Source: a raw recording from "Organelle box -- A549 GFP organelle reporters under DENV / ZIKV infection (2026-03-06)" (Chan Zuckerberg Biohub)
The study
Live A549 human lung adenocarcinoma cells, each well carrying one GFP-tagged organelle marker (MAP4, TOMM70, VPS35, ATG101, ATP1B3 or PEX3), were imaged in 3D every 6 h on a spinning-disk confocal in two uninfected wells, a Dengue-virus well and a Zika-virus well. The collection lets organelles and cell form be compared across these conditions.

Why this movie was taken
It is one field of an uninfected control well (B5), a reference for the infected wells with the same marker. Left: GFP-tagged ATP1B3, a plasma-membrane marker, as a maximum projection that may not span the cells' whole depth (gamma 0.7, fixed contrast; brightest parts can saturate). Right: label-free phase reconstructed from brightfield, one plane. Virtual-stain channels are not shown, and no channel reports infection. Only 4 frames, at 0, 6, 12 and 18 h after the first; the archive says only that filming began a few hours after virus was added to the infected wells. 0.353 µm per pixel. Cells can move, divide or detach unseen between frames. No correction for bleaching, drift or focus. The field was not chosen for what it shows and may be uneventful.

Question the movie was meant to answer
Without virus, what happens over 18 h to the ATP1B3 signal, and to the cells' number, shape and arrangement, if anything?

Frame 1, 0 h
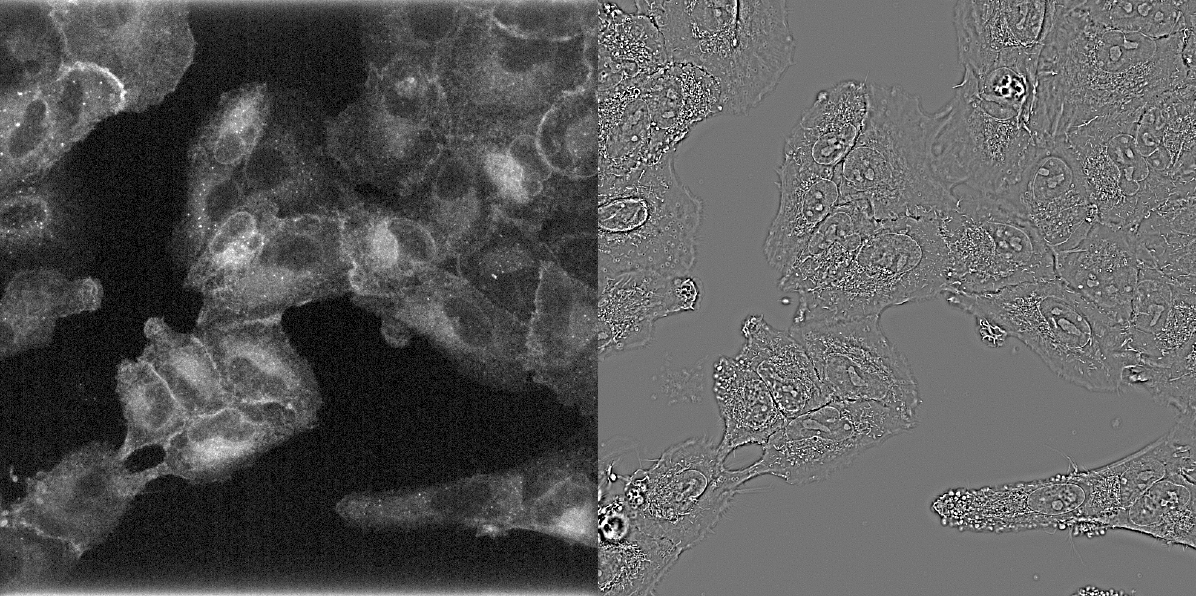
These A549 cells form flat epithelial islands, each cell keeping its ion balance with Na,K-ATPase, which exports three Na⁺ and imports two K⁺ per ATP. ATP1B3 is the pump's β3 subunit; from other work, β subunits help the catalytic α subunit fold, leave the ER and reach the plasma membrane (PMC8192048). GFP-ATP1B3 therefore reports where this subunit sits, not how fast the pump runs. This uninfected well asks how far that distribution, and the cells themselves, drift over 18 h without virus.

The culture is subconfluent: a continuous sheet on one side breaks into small groups separated by bare substrate, about a third of the field, leaving room to spread, migrate and divide. Some free edges already carry small folded, ATP1B3-rich ruffles, which suggests they are actively probing that space. ATP1B3 outlines cells and is strongest along contacts, as in the four-cell group in the close-up, probably because two apposed membranes are seen edge-on there. Beside many nuclei the signal is hazy, and in several cells it is already a compact patch against one side of the nucleus, with a thin rim around some nuclei; this may be subunit in the Golgi and ER, or simply membrane above and below thicker cell bodies summed by projection. Scattered puncta are probably endocytic or secretory vesicles. Signal varies between neighbours, suggesting uneven expression or thickness. In phase, most cells are well spread with intact nuclei, nucleoli and granular cytoplasm; one at the open edge is elongated, and none is clearly in mitosis.

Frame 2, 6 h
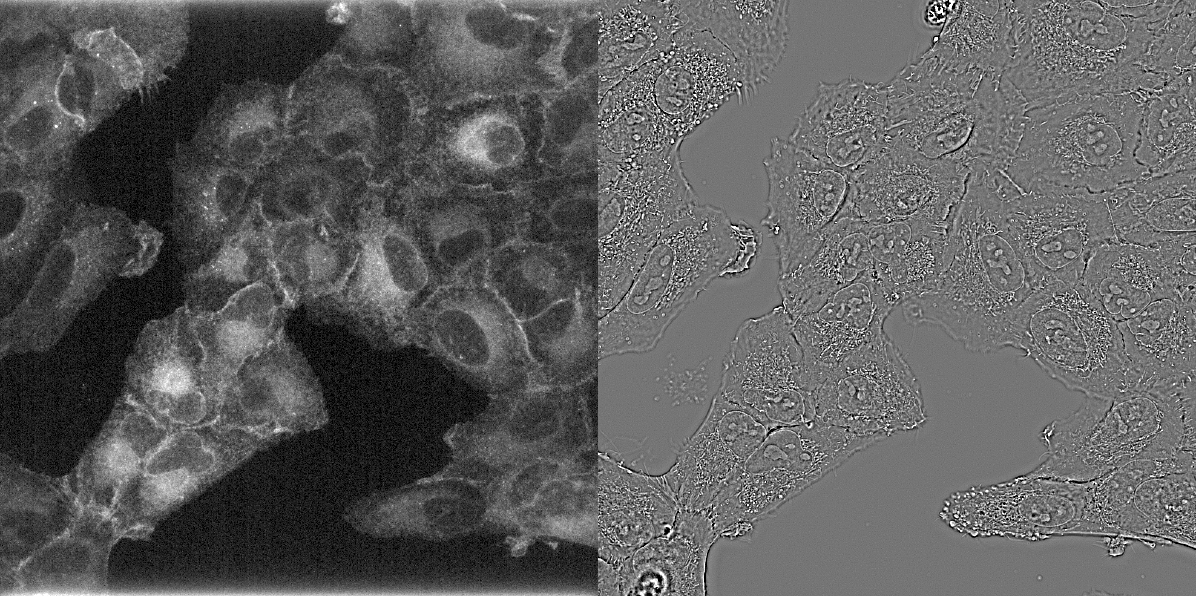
The cells are knitting the islands together, using the free substrate to spread and form contacts, and bare area falls from about 33% to 26% of the field. The former four-cell group now joins the main sheet above more broadly, and the small gap between it and its neighbour below has closed. Across the open space, cells now bridge the elongated edge cell and the sheet. ATP1B3 still marks the cell borders, so the pump subunit stays at the contacts while the cells rearrange. Closure probably comes from protrusion and new cadherin adhesions, neither labelled here. A cell facing the open strip, probably the one that had a small folded tip at 0 h, carries a broader ATP1B3-rich ruffle, which fits active protrusion, though folded membrane alone would look brighter. On the opposite side of the balance, one cell bordering the strip shows a comb of short parallel fibres at its edge, probably retraction fibres, so not every edge is advancing.

The group seems to have gained a cell, but six unseen hours cannot separate division from one moving in; no mitotic figure is visible.

The compact juxtanuclear patches persist, and some nuclei are indented where the patch lies. That favours a Golgi-region or recycling pool over thickness alone, without excluding it.

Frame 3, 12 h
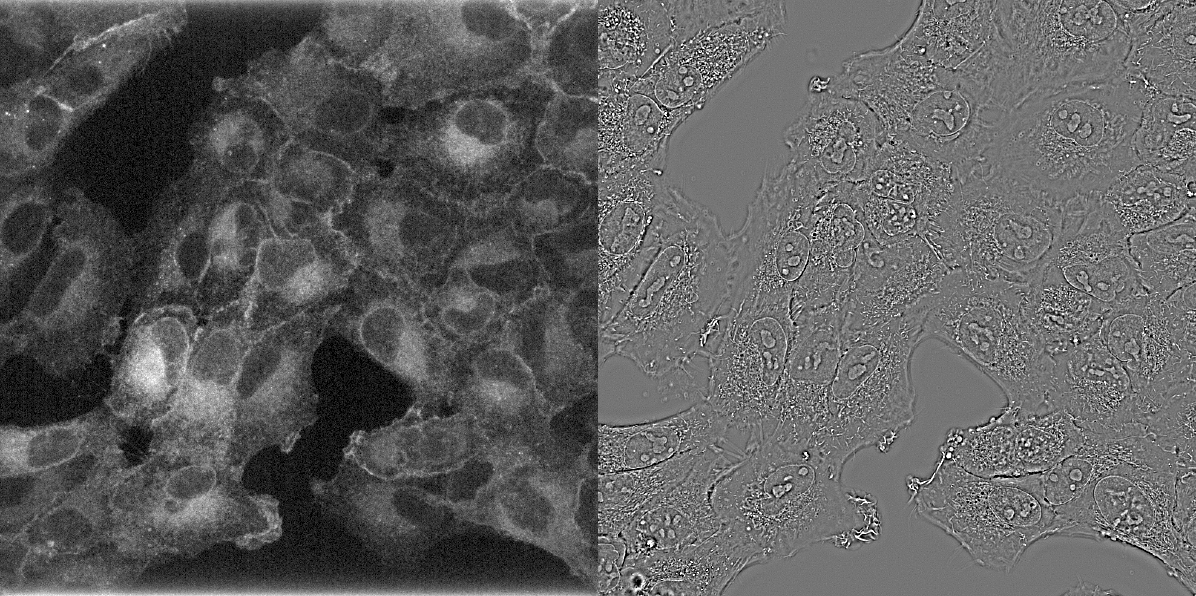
The cells have advanced into the bare substrate from several sides, probably by actin-driven protrusion, since free edges let epithelial cells extend lamellipodia; bare area falls to about 15% of the field. The cells left of the open strip now meet or nearly meet the central sheet, pinching the strip; the broad ruffle that led this front is gone, as expected if it spread or reached a neighbour, and only a smaller one remains along the same cell's edge. Below, cells facing each other across the other gap have narrowed it to a short channel and carry new folded, ATP1B3-rich edges. Six-hour steps hide the route and speed.

The advance is not uniform. Above the pinch, cells on both sides have withdrawn, by about 12 µm at the corner that bore the comb of fibres, so the strip there has widened from roughly 27 to 42 µm. In the lower-left sheet a hole about 12 µm across has opened where cells lay at 6 h, crossed by fine strands, probably retraction fibres or tethers left as neighbours parted.

ATP1B3 keeps the same overall pattern at borders, ruffles and juxtanuclear patches. The thin rims around several nuclei, present since 0 h, suggest some subunit is also in the nuclear envelope and connected ER, where unassembled β is held until it pairs with α (PMC8192048); closely draped plasma membrane remains possible.

No cell is clearly in mitosis. In the central sheet, however, two small nuclei, about 12–15 µm across against roughly 20 µm for most, lie face to face with several small nucleoli each and a fine ATP1B3 line between them, perhaps sisters of an unseen division. Overlap or a binucleate cell is also possible.

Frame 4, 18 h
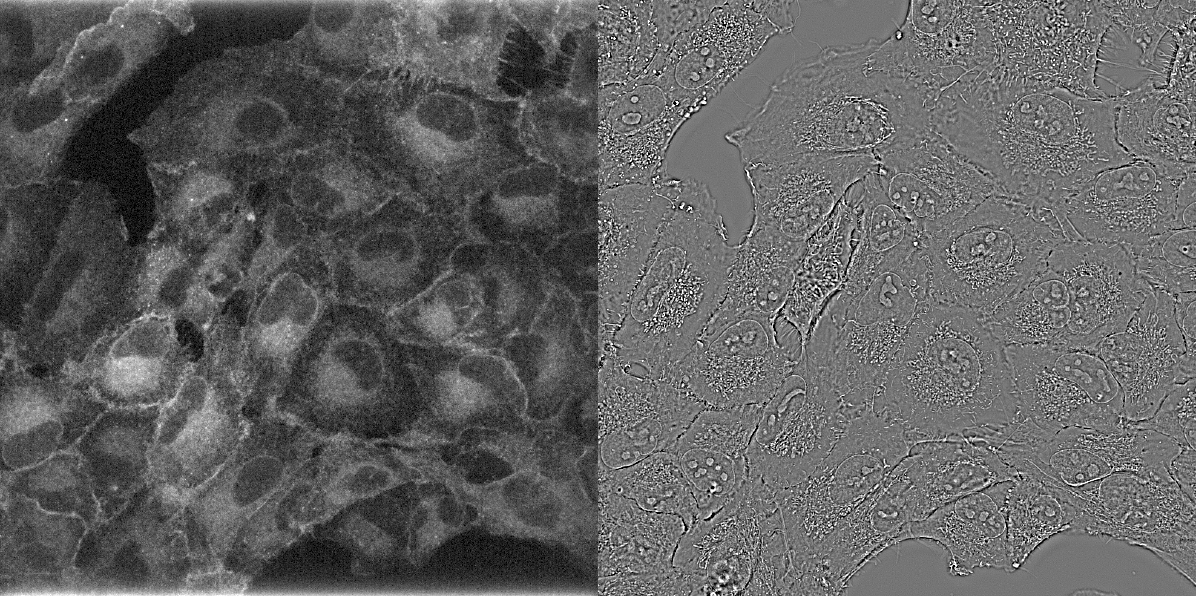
The cells have nearly closed the sheet, leaving about 7% of the field bare: fronts facing each other across the central channel have met, and the ruffle-edged cells there now lie within continuous epithelium. Contact probably suppresses protrusion locally while cadherin adhesions mature, as in other epithelia; here ATP1B3 traces thin shared borders among the lower-left cells, where the 12 h hole has also been covered. Cells still facing bare substrate keep spreading, one sending a broad, thin lamella into the remaining upper strip.

Closure is still not one-way. At upper right a gap about 24 µm wide has opened in formerly covered substrate, between concave cell edges and crossed by fine parallel strands, probably retraction fibres or adhesion tethers left as neighbours pulled apart. In the central group, one cell is narrow, dense and sharply edged beside small gaps, with strands spanning the gaps at its ends. That favours contraction against persisting adhesions; crowding or early death remain possible, and a single time point cannot decide.

ATP1B3 keeps its border, juxtanuclear and nuclear-rim pattern, so cells rearrange without an obvious redistribution of the subunit. No mitosis is evident, and migration prevents attributing any change in cell number to division.

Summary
A549 cells use Na,K-ATPase to sustain their Na⁺ and K⁺ gradients. From other work, its β subunits help the catalytic α subunit fold and reach the plasma membrane (PMC8192048). GFP-ATP1B3 shows where β3 sits, not how fast the pump works.

At 0 h the uninfected cells form a sheet and small groups separated by bare substrate, with ATP1B3 strongest along many contacts. By 6 h the groups join more broadly, and one cell facing open space carries a broad ATP1B3-rich ruffle. By 12 h fronts have advanced in most places, though edges along the upper strip have withdrawn and widened it for a time. By 18 h the central channel has closed, and a broad lamella enters the remaining upper strip, while bare substrate persists there and along the lower edge. Bare area falls from about 33% to 26%, 15% and 7% of the field. Actin-driven protrusion followed by cadherin adhesion probably drives this closure, though neither is labelled. Contacts also part locally: a strand-crossed hole is open at lower left at 12 h and covered by 18 h, when a larger one has opened at upper right. Throughout, ATP1B3 keeps border and perinuclear pools.

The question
The movie answers partly. Without virus, ATP1B3 shows no field-wide loss or relocation from 0 to 18 h: median signal over the cells stays within about 8%. Borders, compact juxtanuclear patches and nuclear rims are present in all four frames, and signal differs strongly between cells. Smaller intensity changes cannot be judged without bleaching and focus correction.

The cells spread and join, as the 6, 12 and 18 h frames show, and mostly stay flat with intact nuclei. By eye, nuclei in the field rise from roughly 33 to a little over 40. A close pair of small nuclei at 12 h hints at a recent division, but no clear mitosis appears, so division and immigration cannot be separated. Two other uninfected fields, one from this well and one from another, also fill in, from about 31% to 4% and from 25% to 7% bare. Closure is therefore ordinary in these controls; infected wells must be compared at matched density.

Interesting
1. Many cells keep a compact ATP1B3 patch beside the nucleus, often with a thin nuclear rim. This could be subunit in the Golgi or recycling compartment, and in the ER awaiting α, more so if the tagged copy is overexpressed, which the record does not say. The patch is clear; its identity is only moderately supported. Co-label Golgi, ER and recycling markers, then block synthesis with cycloheximide and see whether the patch drains.

2. Fine strands cross new gaps at lower left at 12 h and at upper right at 18 h. They suggest that tension pulled neighbours apart while adhesions held, and the first gap was covered again within 6 h. Separation is fairly certain; the cause is not. Image every few minutes with actin, E-cadherin and paxillin labelled, with and without myosin inhibition.

3. One narrow, dense cell lies beside small strand-crossed gaps in the central group at 18 h. It may be contracting against its adhesions, crowded, or starting extrusion or death; confidence is low. Follow it by faster 3D imaging with a caspase reporter and a membrane-integrity dye.

